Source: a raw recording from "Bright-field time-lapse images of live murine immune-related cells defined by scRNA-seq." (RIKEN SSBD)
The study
The depositors filmed single live mouse cells, then isolated each with an automated cell picker and assigned its type by single-cell RNA sequencing. One set covers three cell lines (T cell, leukemia, hematopoietic progenitor); the other covers primary blood CD4+ T, CD8+ T and B cells.

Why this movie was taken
It is one of many recordings in a collection pairing label-free movies with sequencing-defined cell types; it was not chosen for any event. It shows one cell assigned to the hematopoietic progenitor line, from the three-line set, imaged as a mixture (inferred from the file name). Greyscale bright field, Nikon Ti2-E, 20x objective, one focal plane; brightness is optical contrast and depends on focus, not a reporter. 30 frames, 1 min apart, 0 to 29 min. The field is a 32 x 32 µm crop, enlarged 4x from 100 x 100 px (0.08 µm per pixel as shown), with fixed contrast and no frames dropped or averaged. The crop appears re-centred on the cell in each frame (inferred), so travel cannot be read. No treatment is recorded; medium, temperature and substrate are unknown.

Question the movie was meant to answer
No specific question is recorded; what do the cell's outline, size and internal texture look like over 29 min, and do they change?

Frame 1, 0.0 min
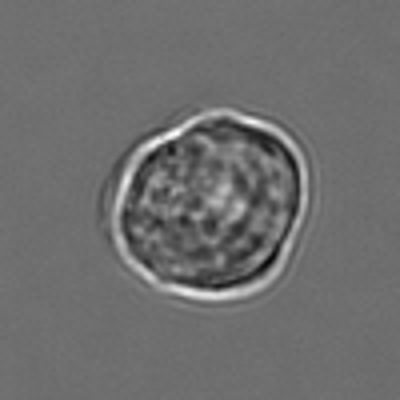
A single hematopoietic progenitor cell, a blood-forming line cell that normally grows unattached or weakly attached, is resting as an intact, rounded but slightly elongated body, about 17 by 15 µm to the outside of its bright rim. Such cells typically carry a large nucleus in a thin layer of cytoplasm packed with mitochondria, vesicles and ribosomes. Beneath the plasma membrane, an actin-myosin cortex holds tension against internal pressure and rounds the cell up; where the cortex weakens or actin polymerises locally, the surface bulges or ruffles.

This cell's edge is sharp and continuous, which fits an intact membrane, yet it is not a perfect circle: one side carries a low, broad bulge flanked by a shallow dent, and other stretches are flattened. That suggests uneven cortical tension or a small protrusion, though one frame cannot show whether it is growing or retracting. A faint outer fringe along one flank could be a thin membrane veil or only diffraction.

The interior is coarsely granular throughout, probably organelles overlying and surrounding the nucleus. No nuclear boundary, metaphase plate or cleavage furrow can be made out, so the cell is most likely in interphase, but without a DNA label that is provisional. The recording can now test how stable this outline, size and texture are over 29 min without a recorded stimulus.

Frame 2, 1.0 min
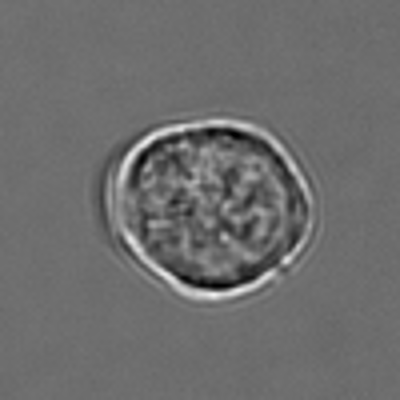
The progenitor is remodelling its surface within a minute. The bulge and its flanking dent have smoothed away, while a new, broad bulge has formed about a quarter-turn around the cell. The cell is now slightly longer along that axis and shorter across it, at roughly constant projected area, so it has changed shape without obvious swelling.

The new bulge holds a cap with few granules, set off from the granular interior by a faint arc. Cytoplasm has probably pushed out faster than organelles could follow, as in a bleb or blunt protrusion where the actin cortex yields and then contracts again. Rolling of a loosely attached cell could instead have carried the old bulge around, and one-minute sampling cannot exclude this. The granule pattern is almost wholly rearranged, which fits organelle movement, rotation or a small focus shift.

A tiny notch beside the bulge may be a membrane fold or an attached particle. The fringe on the opposite flank persists as a clearer double contour, making a thin membrane veil somewhat more plausible.

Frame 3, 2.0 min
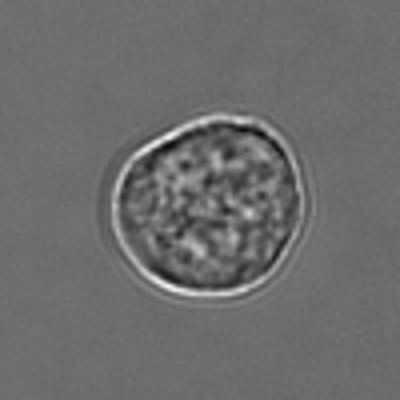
The progenitor has taken back the blunt bulge within a minute of its appearance. That flank is now rounder, the arc and granule-poor cap are gone, and granular cytoplasm lies close to the membrane there. This fits a short-lived bleb-like protrusion: in other cells, actin and myosin rebuild the cortex under a bleb and pull it in over about a minute or two. Rolling that turned the bulge out of view remains possible.

The cell has meanwhile flattened along one neighbouring side and filled out into a low shoulder beside it. Projected area is about the same, so cytoplasm has probably been redistributed under shifting cortical tension, without obvious swelling or shrinkage.

The notch has vanished, favouring a transient fold or loose particle over a lasting structure. The distinct double contour has faded to a fringe like that around much of the cell, so the earlier membrane-veil reading now looks weaker than diffraction. The granules have again rearranged beyond tracking.

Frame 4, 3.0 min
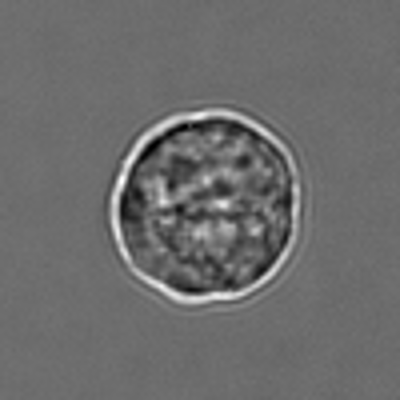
The progenitor has rounded up again: the flattened side has filled out, the shoulder beside it is gone, and length and breadth are now nearly equal. Projected area is about the same, given a thicker bright rim that probably reflects a small focus change. This fits an actin-myosin cortex evening out its tension and returning cytoplasm to the flattened flank, though rolling could also present a rounder profile.

Rounding is not complete. A low swelling between two slight dents has appeared on the side opposite the former flat, and a neighbouring stretch has flattened. Both are far smaller than the bulge at 1 min, so cortical tension is probably still uneven, but only weakly.

Inside, granules now outline an irregular dark line across the middle, with a curved line below it. These could mark a nuclear fold or edge, or aligned organelles. The line is too patchy to call a metaphase plate, and it must persist to count as structure.

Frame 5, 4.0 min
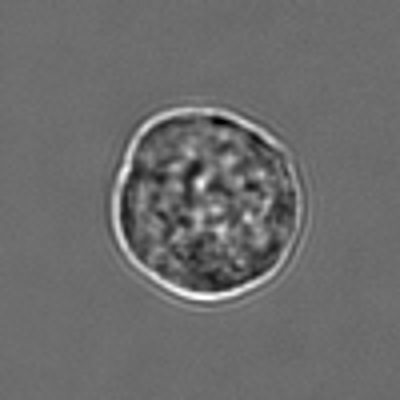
The progenitor has lost its brief roundness and is deforming at new sites, so the even outline at 3 min was probably a passing state of a cortex whose tension keeps shifting. The low swelling and its two dents have smoothed into an even curve. Roughly opposite, one flank has flattened and now ends in a blunt corner, beyond which the cell bulges gently behind a thinner, fainter rim. A second broad bulge, with rather smooth cytoplasm beneath it, ends at a shallow dent. Projected area is about unchanged, which fits actomyosin drawing in some stretches while cytoplasm fills out weaker ones; rolling could still contribute.

The dark midline and the curved line below it have not persisted, and scattered granules occupy their place. This argues against a stable, fixed structure such as a metaphase plate, although rotation or a focus change could hide a nuclear fold. Fine lines beneath the blunt corner might be membrane folds, but diffraction at the edge is as likely.

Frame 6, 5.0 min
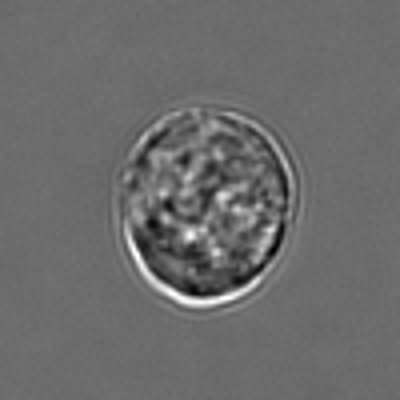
The progenitor has lengthened into a blunt oval, now about 16 by 14 µm where it was nearly as broad as long a minute ago. Projected area is about the same or slightly smaller, within the uncertainty of a blurred edge, so cytoplasm has probably been redistributed as the cortex tightened across the short axis. Tilting or rolling of a loosely attached cell could give the same profile.

The flattened flank and blunt corner have filled into a smooth curve, so these too lasted no more than about a minute. A small new dent now interrupts that side lower down. At the nearby end of the long axis, a smoother, granule-poor crescent lies beneath the membrane, perhaps cytoplasm pushed ahead of the organelles.

The opposite end and one flank have a faint, broken rim. This could reflect fine surface folding, but tilt or focus is likelier; the retained granular contrast gives no sign of rupture. The granules have again rearranged, without a recognisable nuclear boundary.

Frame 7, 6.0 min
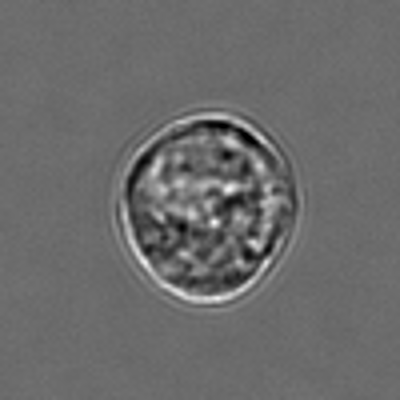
The progenitor has shortened from its oval and is pushing out one flank, so the elongation at 5 min was another short-lived shape. It now measures roughly 15 by 14 µm at similar projected area, which fits redistribution of cytoplasm without clear swelling. The flank that carried the small dent now bulges into a blunt corner between two flattened stretches. There the rim is thin and faint, and a curved band of bright granules lies inside a smoother margin. As at 1 min, cytoplasm has probably filled a locally yielding cortex ahead of the organelles, although rolling or tilt could give the same view.

At the end that held the granule-poor crescent, granular texture now lies closer to the membrane, so organelles may have followed the fluid in. The formerly broken rim is continuous again, supporting tilt or focus over damage. The granule band continues as a patchy arc around the upper cell, possibly the edge of an organelle-rich core or nucleus, but it needs to persist.

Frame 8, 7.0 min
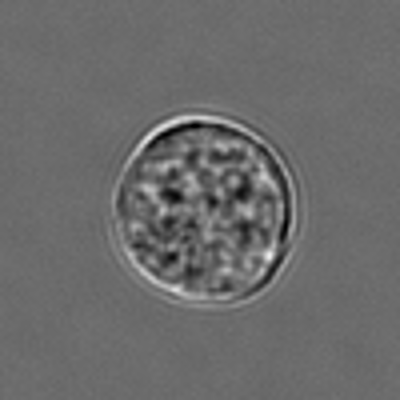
The progenitor has drawn in its blunt corner and become rounder, about 15 by 14 µm at similar projected area. The flank that jutted out is now a smooth curve, so this protrusion, like the earlier ones, was no longer in view a minute later. Cortical actomyosin has probably evened out tension there, though rolling could also have turned the corner away.

The surface is not at rest. Just beyond that flank, a slight kink marks the start of a low bulge, where a thin, granule-free crescent separates the membrane from a bright inner line. Cytoplasm may again be filling a yielding stretch of cortex ahead of the organelles, but the crescent is narrow and a tilted edge could look similar. Two stretches on the opposite side are mildly flattened.

The patchy granule arc has not persisted, which weakens its reading as a nuclear edge. Granules now look more evenly scattered, through organelle movement, rotation or a focus shift.

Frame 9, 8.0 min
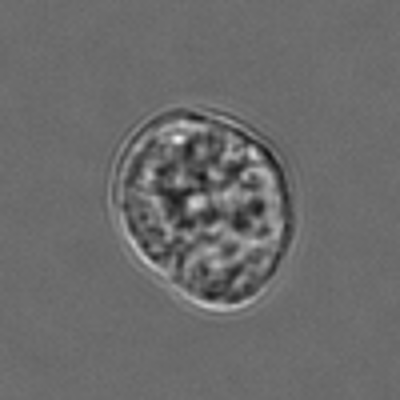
The progenitor has stretched into a blunt oval again, now about 16 by 13.5 µm at similar projected area, so cytoplasm has probably been squeezed along one axis without obvious swelling. Two roughly opposite flanks have flattened, one with a very shallow dent, while both ends bulge. Stronger cortical actomyosin contraction along those flanks would do this, though rolling or tilt could turn a longer profile into view.

The ends differ. One, flattened a minute ago, has filled out behind a smooth crescent with an inner bright line, so fluid cytoplasm has probably moved ahead of the organelles. At the other end, the kink beside the low bulge is gone and granules lie close to the membrane, as if organelles had followed the fluid in, or a tilted edge had turned away.

The flattened flanks do not form a paired, deepening furrow, so this is not evidence of division. The granules have again rearranged, including a bright central spot that may be a vesicle or a focus effect.

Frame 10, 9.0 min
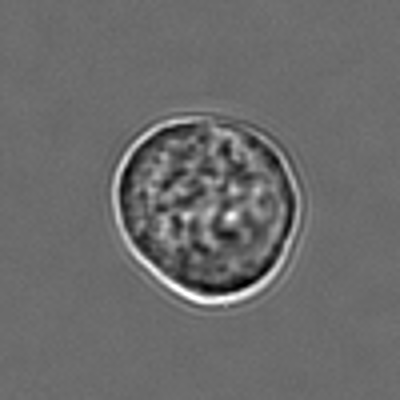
The progenitor has relaxed from its oval back toward a round shape, now about 15 by 14 µm, so this elongation again lasted no more than a minute or so. One flattened flank has filled into an even curve, which fits cortical actomyosin easing there. The opposite flank stays flat, though its shallow dent has gone. That persistence suggests a stretch of cortex still held tight, and makes complete rolling over this minute less likely, although partial turning remains possible. Projected area is similar, allowing for a thicker bright rim that probably reflects a focus shift.

At one end of the rounded flank, the rim breaks at a small step with bright granules just inside. This may be a membrane fold or the edge of a low bulge; nothing suggests rupture. The smooth crescent at the neighbouring end is no longer distinct, but focus may have hidden it. The granules look finer and rearranged, and the bright spot now lying off-centre cannot be identified as the earlier one.

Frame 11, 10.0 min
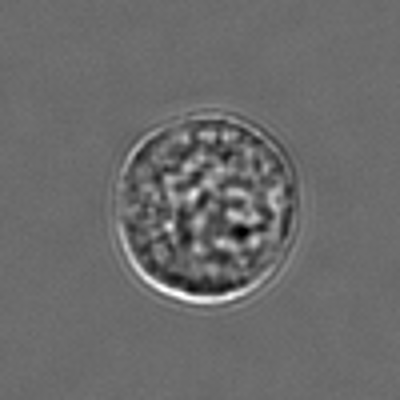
The progenitor has rounded up almost completely, now about 15 by 14.5 µm at similar projected area. The flank that stayed flat from 8 to 9 min has filled into an even curve, so the stretch of tight cortex inferred there, if real, has probably eased within two minutes or so. As at 3 min, cortical tension seems briefly balanced, though rolling could also hide a remaining flat side.

The small step in the rim has closed into a continuous curve, with a row of granules just beneath, which supports a passing fold or low bulge rather than damage. On one side, a short dark sliver separates the faint rim from an inner bright line, possibly a shallow, granule-poor swelling. The rim is thinner and fades elsewhere too, so focus or tilt could produce this.

Inside, coarser granules crowd the centre beside a finer-textured margin. This could be organelles over the nucleus, but no closed nuclear edge is visible and the pattern must persist.

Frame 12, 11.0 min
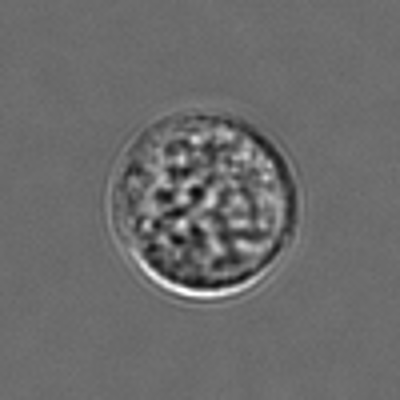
The progenitor has stayed round for a second minute, the first time roundness has lasted across consecutive frames. It measures about 15 by 15 µm at similar projected area, with no large bulge or flat flank, so cortical actomyosin tension is probably nearly balanced for now, without obvious swelling or shrinkage.

The short dark sliver of a minute ago now continues as a long, smooth crescent along that flank, bounded inside by a fine bright line. Fluid cytoplasm may have spread under the membrane ahead of the organelles, but the outline there has not clearly moved outward. The rim is also bright at only one end of the cell and nearly lost elsewhere, so tilt or focus is at least as likely. A slight kink ends the crescent and could be a small fold.

The coarse central cluster has not persisted: dark, coarse granules now lie mostly toward the opposite flank, with finer ones beside the crescent. This weakens its reading as organelles over a fixed nucleus, though rotation could have moved it.

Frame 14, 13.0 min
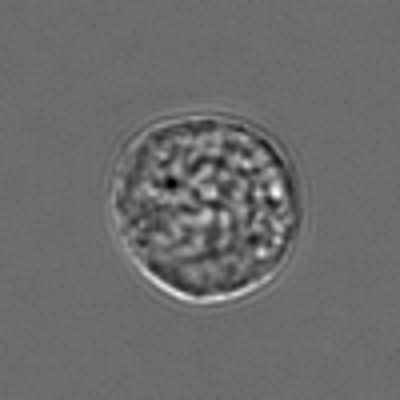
The progenitor held its round form through 12 min, then began to deform again by 13 min, so its longest round spell, about three minutes, was still temporary. It remains about 15 by 14.5 µm at similar projected area, but two straightened stretches of its lower edge now meet at a blunt corner, and the upper flank opposite is slightly flat. Cortical actomyosin has probably tightened unevenly again, with no obvious swelling; a small roll could contribute.

Inside the blunt corner, a smoother cap is set off from the granular interior by a faint curved line. As at 1 min, cytoplasm may be filling a yielding region ahead of the organelles, though here the outward push is slight. The long crescent at 11 min had shrunk and become patchy by 12 min without the edge moving in, which favours tilt or focus over fluid spreading beneath the membrane.

Bright granules now gather near one flank, replacing the earlier coarse cluster, and no nuclear boundary has emerged. The faint, uneven rim opposite them could be small folds or tilt.

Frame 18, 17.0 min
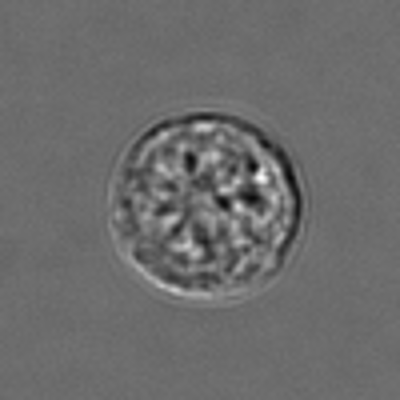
The progenitor evened out its surface again and has stayed nearly round for about four minutes, so the three-minute spell noted earlier is no longer the longest. The blunt corner and its smooth cap were gone by 14 min, and the cell remains about 15.5 by 15 µm, with no obvious swelling. Cortical actomyosin is probably better balanced than during the early bulging, though rolling could hide some deformation.

Small local changes continue along one side: a granule-poor cap at 15 min, a tiny bump at 16 min, and now a kink beside a low, smooth swelling. That stretch of cortex may be yielding repeatedly, but these could be separate folds. The broad dark rim with a bright inner line also waxes and wanes without outward movement, so focus or tilt is likelier than fluid beneath the membrane.

Between 16 and 17 min much of the granule pattern stayed in place, turned by only a few degrees, most clearly in the half with the dark granules. The cell therefore neither rolled far nor fully mixed its organelles in that minute. Dark granules now loosely ring a paler centre, perhaps organelles around the nucleus, but the ring must persist to count; it shows neither a nuclear boundary nor division.

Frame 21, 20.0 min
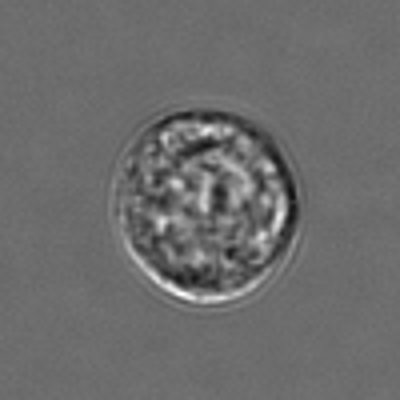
The progenitor kept reshaping only gently, so its cortex probably remains close to balanced but not fixed. The kink and low swelling had smoothed away by 18 min. At 19 min two upper flanks straightened slightly, giving a more angular outline, and by 20 min they had mostly rounded again. The cell has become slightly elongated, about 16 by 14.5-15 µm at similar projected area, without obvious swelling: its long axis exceeds the short one by nearly a tenth, against about a twentieth at 17-19 min. Brief, uneven actomyosin tightening would fit, although a small roll or tilt could also alter the profile.

The dark granules around a paler centre had dispersed by 18 min, which weakens the reading of organelles around a fixed nucleus. A short dark bar and a curved bright line now lie above a pale central streak. They could be a nuclear fold or edge, or aligned organelles, but they were not evident a minute earlier, and the texture changes with focus and rotation. With no paired furrow or sustained plate, there is still no evidence of division.

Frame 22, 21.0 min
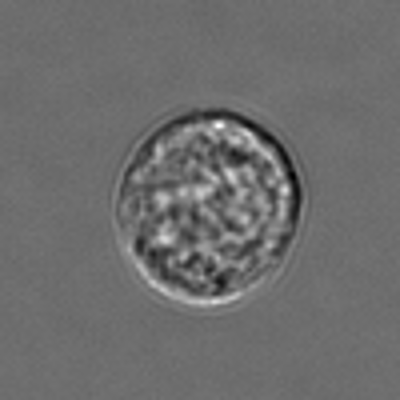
The progenitor has turned within the minute. Part of its granule pattern, best in the upper half, can be matched to that of a minute earlier if the interior is turned by about 33° in the plane of view, so the cell or its contents rotated largely as one block. Turning a rounded cell about the viewing axis would do this without altering its outline; a slow swirl of the cytoplasm is possible but less likely.

The short dark bar, curved line and pale streak are no longer in their old places. The dark patch now to one side lies near where such a turn would carry the bar, so the bar may have survived. The match is only partial, so organelle movement, tilt or focus changed the rest, and a loose row of bright granules across the middle has no clear forerunner. No nuclear edge is established.

The outline stays slightly elongated, about 16 by 14.5-15 µm at similar projected area. Cortical tension is probably still fairly even, without obvious swelling, and no bulge or flat flank has formed.

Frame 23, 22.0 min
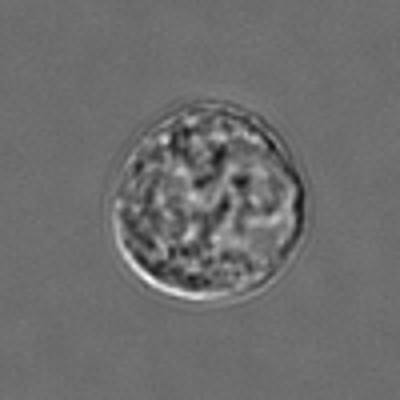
The progenitor is deforming more strongly, adding a corner to the slight elongation of the last two minutes. One upper flank has straightened and now meets the neighbouring side at a blunt corner, beyond which the cell bulges slightly. It measures about 16 by 15 µm at similar projected area. Cortical actomyosin has probably tightened along the straight stretch while the adjoining cortex yielded, without obvious swelling; a partial roll could give a similar profile.

Behind the bulge, a broad region of cytoplasm now looks smoother and holds few granules, while coarse dark granules gather near the cell's centre and finer ones fill the opposite half. Fluid cytoplasm may have moved toward the yielding side ahead of the organelles, but this region is much deeper than the earlier caps, so it could instead be part of the nucleus brought into view by rotation or focus. A faint double contour outside the straight flank could be a thin membrane fold or diffraction. The central row of bright granules has not persisted.

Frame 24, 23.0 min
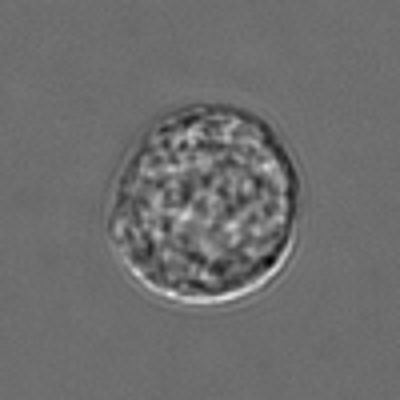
The progenitor has smoothed one side and deformed the other, so its uneven cortical tension has probably shifted across the cell within a minute. The blunt corner and straight flank of 22 min have rounded into an even curve. Roughly opposite, the flank has flattened, with a slight dent near its upper end, and its lower end juts out as a small, blunt swelling holding a few bright granules. Cortical actomyosin may have tightened along the new flat stretch and pushed cytoplasm into a weaker spot beside it. The cell is now about 16.5 by 15 µm, somewhat more elongated than at 17-19 min, at similar projected area and without obvious swelling; a partial roll could give the same view.

The deep, smooth region is gone, and finer granules now fill the cell almost evenly. Organelles may have followed the fluid in, but so wide a change favours rotation or a focus shift, leaving the nuclear reading unsupported. The faint double contour outside the old straight flank has also gone, so it marked no lasting membrane fold.

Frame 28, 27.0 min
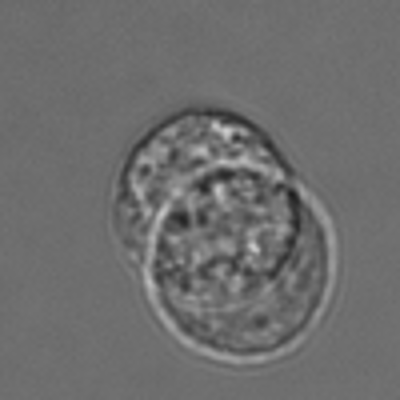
A second round body, most likely another cell or a ghost, has moved into partial overlap with the progenitor. At 24 min it was a pale, thin-edged dome reaching about 4 µm beyond the cell. By 25 min only a narrow crescent showed, which widened at 26 min, and by 27 min a complete circle about 15 µm across could be traced over the progenitor.

The dome's arc at 24 min already fits a circle of about 15-16 µm, so the body did not inflate: only the distance between the two centres changed, from roughly 3-4 µm to 5-6 µm. A bleb, in which membrane leaves its cortex and fills with fluid, should widen as it grows, and one this large would need water to enter, yet the granular cell keeps roughly its original size. Shifting overlap at different heights explains the steady size and back-and-forth better. The exposed part was nearly featureless at 24 min but holds low-contrast granules at 27 min, as a body coming nearer focus would. Division is unlikely: no furrow came first, and neither body is smaller.

The progenitor's own granule pattern turned by about 35° in plane between 23 and 24 min, largely as a block, so this loosely held cell was rotating as the second body appeared.

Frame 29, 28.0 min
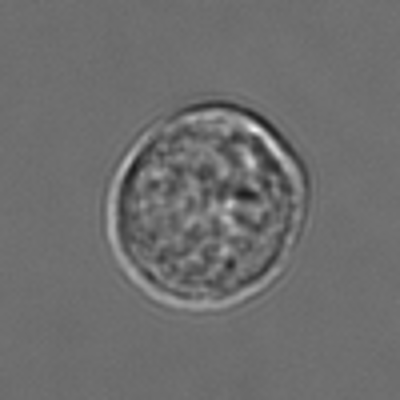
Only one outline remains, so the second body has left view or lies almost exactly over or under the progenitor. This further favours a separate cell or ghost over a giant bleb. Pulling in a bleb as wide as the cell within a minute would be very fast for a rebuilding cortex, which in other cells takes one to two minutes even for small blebs [PMC4632591], and the returned fluid should have enlarged the body noticeably. Fusion or full engulfment should also leave something larger, roughly 19 µm across if the two volumes combined. Instead the remaining cell is a blunt oval of about 17 by 15 µm.

A single cell is the simpler reading. The dark crescent outside one upper flank is not good evidence for a second outline, because that same flank has been darker-rimmed since about 10 min, even while the granules turned; it is probably optical shading or tilt. The bright rim around the rest resembles that of the second body, so which of the two bodies remains is uncertain, although a focus change could brighten the progenitor's own rim. The short dark bar inside is new and is probably a cluster of organelles; nothing indicates division.

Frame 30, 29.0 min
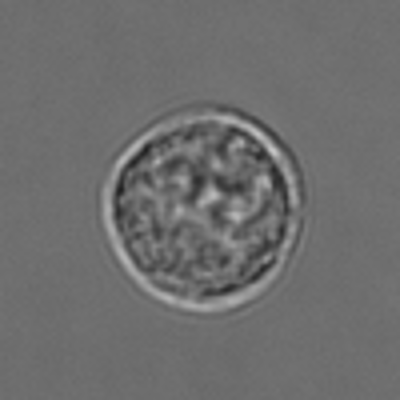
The cell in view is intact and has rounded up, from about 17 by 15 µm to about 16.5 by 16 µm, and the second body has not come back. The dark crescent outside the upper flank has thinned and faded, while a bright rim with a dark inner edge now surrounds nearly the whole cell. Two stacked bodies would have to stay aligned for two frames, so a single cell, slightly out of focus, is the likelier reading. Its rim and size match those of the progenitor in the opening minutes, when the rim was also bright all round, but after the overlap its identity is not certain. The second body's identity also stays unresolved.

The upper flank opposite the crescent has straightened slightly into a blunt corner, probably from mild, uneven cortical tension. The short dark bar has given way to coarse dark and bright patches near the centre, so it was not a lasting structure, though rotation or focus could hide it.

Over 29 min, the cell's outline repeatedly deformed and recovered and its granules rearranged, without sustained swelling, visible rupture or a sign of division.

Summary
A hematopoietic progenitor keeps its form through a balance between internal pressure and a contractile actin-myosin cortex, so uneven cortical tension can push cytoplasm into local bulges. This cell stayed about 15-16 µm in mean diameter. From 0 to 9 min it reshaped nearly every minute: bulges came and went, sometimes as granule-poor caps (1 min), and it lengthened into blunt ovals (5 and 8 min) between rounder states. From 10 to 19 min it was rounder, with weak deformations at 13 and 19 min. From 20 to 23 min it lengthened slightly again and formed a corner and a small swelling (22-23 min). Cortical tension probably evened out only for a time, although rolling could produce or hide some changes.

The granules rearranged beyond tracking at most one-minute steps. At 20-21 and 23-24 min, however, part of the pattern turned as a block by about 35°, so the cell or its contents rotated. At 24-27 min a second round body overlapped the cell. It measured about 15-16 µm throughout, so it shifted rather than grew, and by 28 min a single outline remained. A separate cell or ghost is likelier than a giant bleb. I saw no furrow, rupture or sustained swelling.

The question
The movie answers partly. It answers clearly for outline: the cell changes between bulged, oval and round forms within a minute (0, 1, 5 and 8 min). Its length exceeds its breadth by about 11% on average at 0-9 min, 7% at 10-19 min and 11% again at 20-23 min. Whether each change was true deformation or rolling is unresolved.

Size shows no clear trend. The readings near 16 µm come at both ends (0-4 and 28-29 min), where the rim is bright and probably out of focus, and the smaller ones lie between. A 1 µm error in diameter means about 20% in volume, so modest swelling cannot be excluded. After the overlap it is also uncertain which body remains.

Texture stays granular while its pattern changes constantly (compare 5, 10, 21 and 29 min). Rotation in the plane accounts for part of the change in two steps, and at 16-17 min much of the pattern stayed put. Elsewhere one focal plane cannot separate organelle movement, out-of-plane rotation and focus, and no nuclear boundary was established.

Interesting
1. The progenitor was rounder from about 10 to 19 min, then lengthened modestly again before the second body appeared. Recovery from handling would predict lasting roundness, so a passing change in cortical tension or attachment fits better. I am only moderately sure of the pattern and unsure of its cause, with one cell and no recorded conditions. Test: score outline roughness in many progenitors, with an F-actin reporter and myosin inhibition, varying time since plating.

2. The second body at 24-27 min could be a neighbouring cell, a ghost or a giant bleb. I favour overlap with a separate body, with moderate confidence, because its diameter barely changed while its offset did. The earlier smooth crescents do not need overlap: the dark side of the rim faced the same way from about 10 min, as optical shading or tilt would. Test: inspect the uncropped field, then repeat with z-stacks, a membrane dye and a viability dye.

3. The granule pattern turned by about 35° within a minute at 20-21 and 23-24 min. This suggests rotation of a loosely held cell, with moderate confidence, though cytoplasmic swirling is possible; most other steps cannot be matched. Test: image nuclear, membrane and mitochondrial labels in three dimensions every few seconds; whole-cell turning would carry surface and interior together, while independent paths sensitive to microtubule disruption would indicate transport.

